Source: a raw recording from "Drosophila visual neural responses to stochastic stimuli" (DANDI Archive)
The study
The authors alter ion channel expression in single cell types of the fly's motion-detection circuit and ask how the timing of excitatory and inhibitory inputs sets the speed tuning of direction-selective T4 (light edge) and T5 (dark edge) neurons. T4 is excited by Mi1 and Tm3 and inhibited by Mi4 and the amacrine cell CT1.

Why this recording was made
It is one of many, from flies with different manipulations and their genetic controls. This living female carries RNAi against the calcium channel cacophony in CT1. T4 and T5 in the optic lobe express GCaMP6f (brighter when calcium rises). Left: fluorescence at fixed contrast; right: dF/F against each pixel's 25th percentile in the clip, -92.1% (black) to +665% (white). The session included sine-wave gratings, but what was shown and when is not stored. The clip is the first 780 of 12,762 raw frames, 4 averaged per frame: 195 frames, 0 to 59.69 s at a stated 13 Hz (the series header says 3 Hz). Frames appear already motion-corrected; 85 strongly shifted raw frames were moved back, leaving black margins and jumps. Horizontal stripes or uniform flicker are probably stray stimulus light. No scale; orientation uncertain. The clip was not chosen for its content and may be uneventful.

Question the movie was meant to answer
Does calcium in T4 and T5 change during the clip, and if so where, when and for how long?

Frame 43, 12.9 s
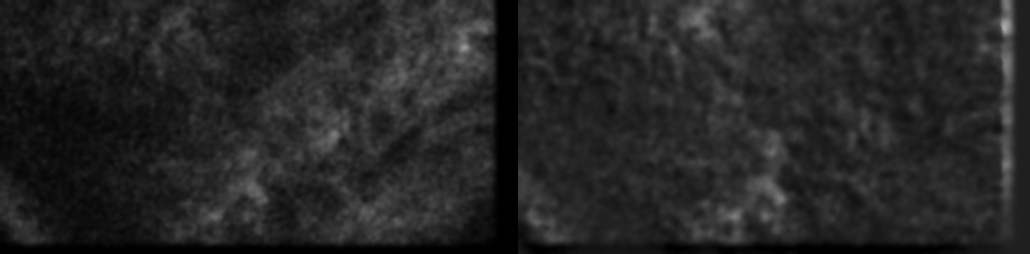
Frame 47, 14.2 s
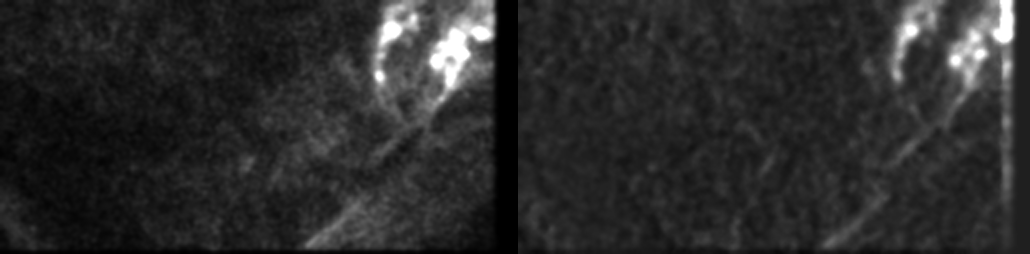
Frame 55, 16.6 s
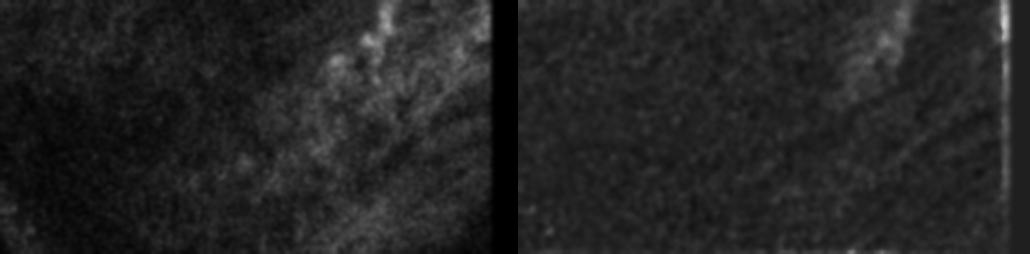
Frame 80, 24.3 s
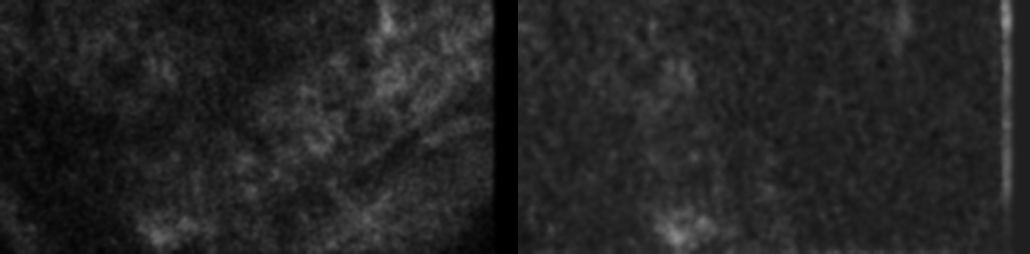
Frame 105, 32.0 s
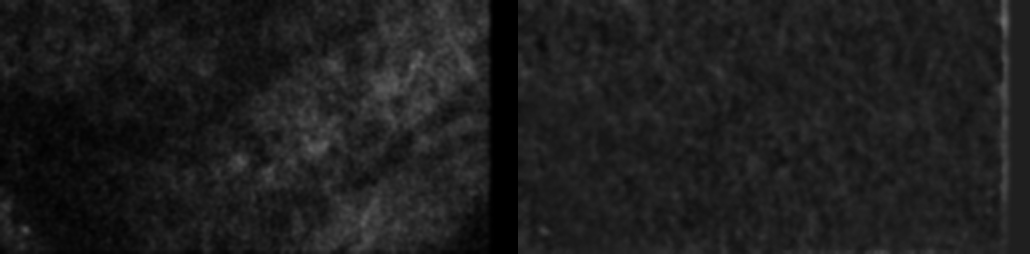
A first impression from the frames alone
The terminals fire in the same order, corner first, in both sweep directions, while the dim neuropil reverses. Seen: in the inward episode the corner boutons rise from 12.9 s, the second branch is bright at 14.2 s and the varicosities beyond it peak at about 14.8 s. In the outward episode the corner is again faintly first (32.6 s), the second branch joins by 32.9 s and farther varicosities by 33.2 s. The order is compressed but not reversed. The large-scale order of the dim neuropil does reverse. Known: a retinotopic array crossed by opposite motion should be activated in opposite orders. Inference: the terminal order may reflect cell-specific latency, two overlapping subtype populations, or stimulus motion along another axis, rather than a simple map of stimulus position. I found no account of this in the background.

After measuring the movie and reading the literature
Bright terminals keep their order under opposite sweeps
In one of six flies, three groups of bright nerve endings lit up in the same order during two oppositely travelling waves of activity, possibly because they meet the wave almost together and differ mainly in how fast they respond.

Tests that would settle the cause (stimulus log, receptive fields, raw 13 Hz frames, later repeats) could not be run. What can be said concerns one pair of strong opposite sweeps and three terminal groups in one of six flies; three groups repeat an order by chance one time in six.

Activity crosses the left strips left to right near 12 and 24 s, and right to left near 35 and 47 s. Five other flies are active at about the same times, so a shared moving stimulus is likely but inferred. In the left strips onset order reverses between sweeps 1 and 3 (rho -0.79); in the bright right region it does not (+0.66). This holds at every threshold tried, +0.36 to +0.70 against -0.31 to -0.77 in the left control, and without the varicosities. Simulated four-frame averaging did not create it from a common onset or from position alone.

The steps differ in strength. Varicosities follow the second branch by 0.48 s, then 0.22 s. The corner clearly leads the branch in sweep 1, but by only 0.06 s in sweep 3, below the 0.31 s frame interval. In the weak sweeps corner and branch rise in one frame with different beads, so nothing repeats independently.

Retinotopy need not be violated. Splitting onset into position and latency gives 0.24 s of position and 0.42 s of latency in the right region, against 1.29 and 0.54 s in the left strips; control fly other4, with 0.80 s of position, reverses. Endings that meet the stimulus almost together would fire in latency order either way. The same beads light in both sweeps (0.79-0.91), against two populations.

Several results speak against a simple fixed latency. Same-direction sweeps 1 and 2 agree less (+0.23) than opposite sweeps 1 and 3. The corner's early lead shrinks tenfold between sweeps. Brighter spots rise earlier. Few simulated latency runs reach the observed correlation. A stimulus edge appearing at this region's end in sweep 3, or motion on a second axis, remains open, so I give latency about even odds.

None of five other flies clearly shows it, and nothing links it to CT1. The source paper could not be opened. The nearest paper opened, PMC5047565, maps terminal responses averaged over motion; onset order is not reported in the passages read. The observation stands, its cause is untested, and its likely explanation is ordinary.

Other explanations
1. Stimulus-edge effect (25%). In sweep 3 this region fires first and nearly together, as when an edge appears at a screen border; in sweep 1 it is last and the corner ramps. For: corner, branch 2 and axon lie within 0.1 s in sweep 3, and the compressed lag. Against: varicosities still lag 0.22 s.

2. Motion along another axis, or a second stimulus component (15%). Latency runs right to left along x in all four sweeps (rho -0.64, -0.39, -0.50, -0.39). A fixed folded map would reverse; an extra component need not. Cannot be tested without the log.

3. Two populations, one per direction (5%). Against: same bead pattern in sweeps 1 and 3, at pixel resolution only.

4. Artefact (5%). Clipping: order survives in 24 unclipped spots. Brightness: partial rho +0.64. Averaging: simulated common onset never reached +0.65 in 500 runs. Black margins in frames 39-42: inner corner flat at 6-9% before rising. Frame 110 blends shifted and unshifted raw frames, after the onsets used. Focus change was not measured separately.

5. Conduction along one neurite: unlikely; axon sites rise after corner and branch 2 (medians 14.24 against 13.93 and 14.01 s; 32.96 against 32.75 and 32.82), and lags are too long (general knowledge).

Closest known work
Nearest opened: PMC5047565 (passages): calcium maps of T4/T5 terminals in the lobula plate for each motion direction. Same: cell types, two-photon calcium, spatial maps. Different: gratings, responses averaged over the movement period, no onset order in the passages read. Left as new: terminal groups in one fly keeping onset order under opposite sweeps.

PMC7069908 (passages): review; four T4/T5 subtypes per column ending in four layers, so cells of one column need not be ordered by sweep position. No onset-order data seen.

PMC2876097 (passages): retinotopic dendritic calcium maps in blowfly tangential cells; different cells, no comparison of order under opposite motion seen.

PMC10522332 (passages): T4, T5, HS, CH calcium imaging, region averages; no order analysis seen.

PMC8371135 (passages): T5 inputs; nothing on order seen.

PMC5582866 (abstract only): directional tuning of T4/T5 subtypes; order not mentioned.

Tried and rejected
Clipping as cause (rejected at half-rise; weak at 20%). Brightness as cause (partial rho +0.64). Averaging as cause (simulation). Hidden earlier corner onset (rejected for the inner corner). Separate populations per direction (bead patterns). Varicosities as sole cause (terminals without them still +0.49 to +0.75). Weak sweeps as repeats: uninformative at 0.31 s. Fixed order as general in these flies: not supported. Raw 13 Hz frames and the remaining 11,982 raw frames were not available.

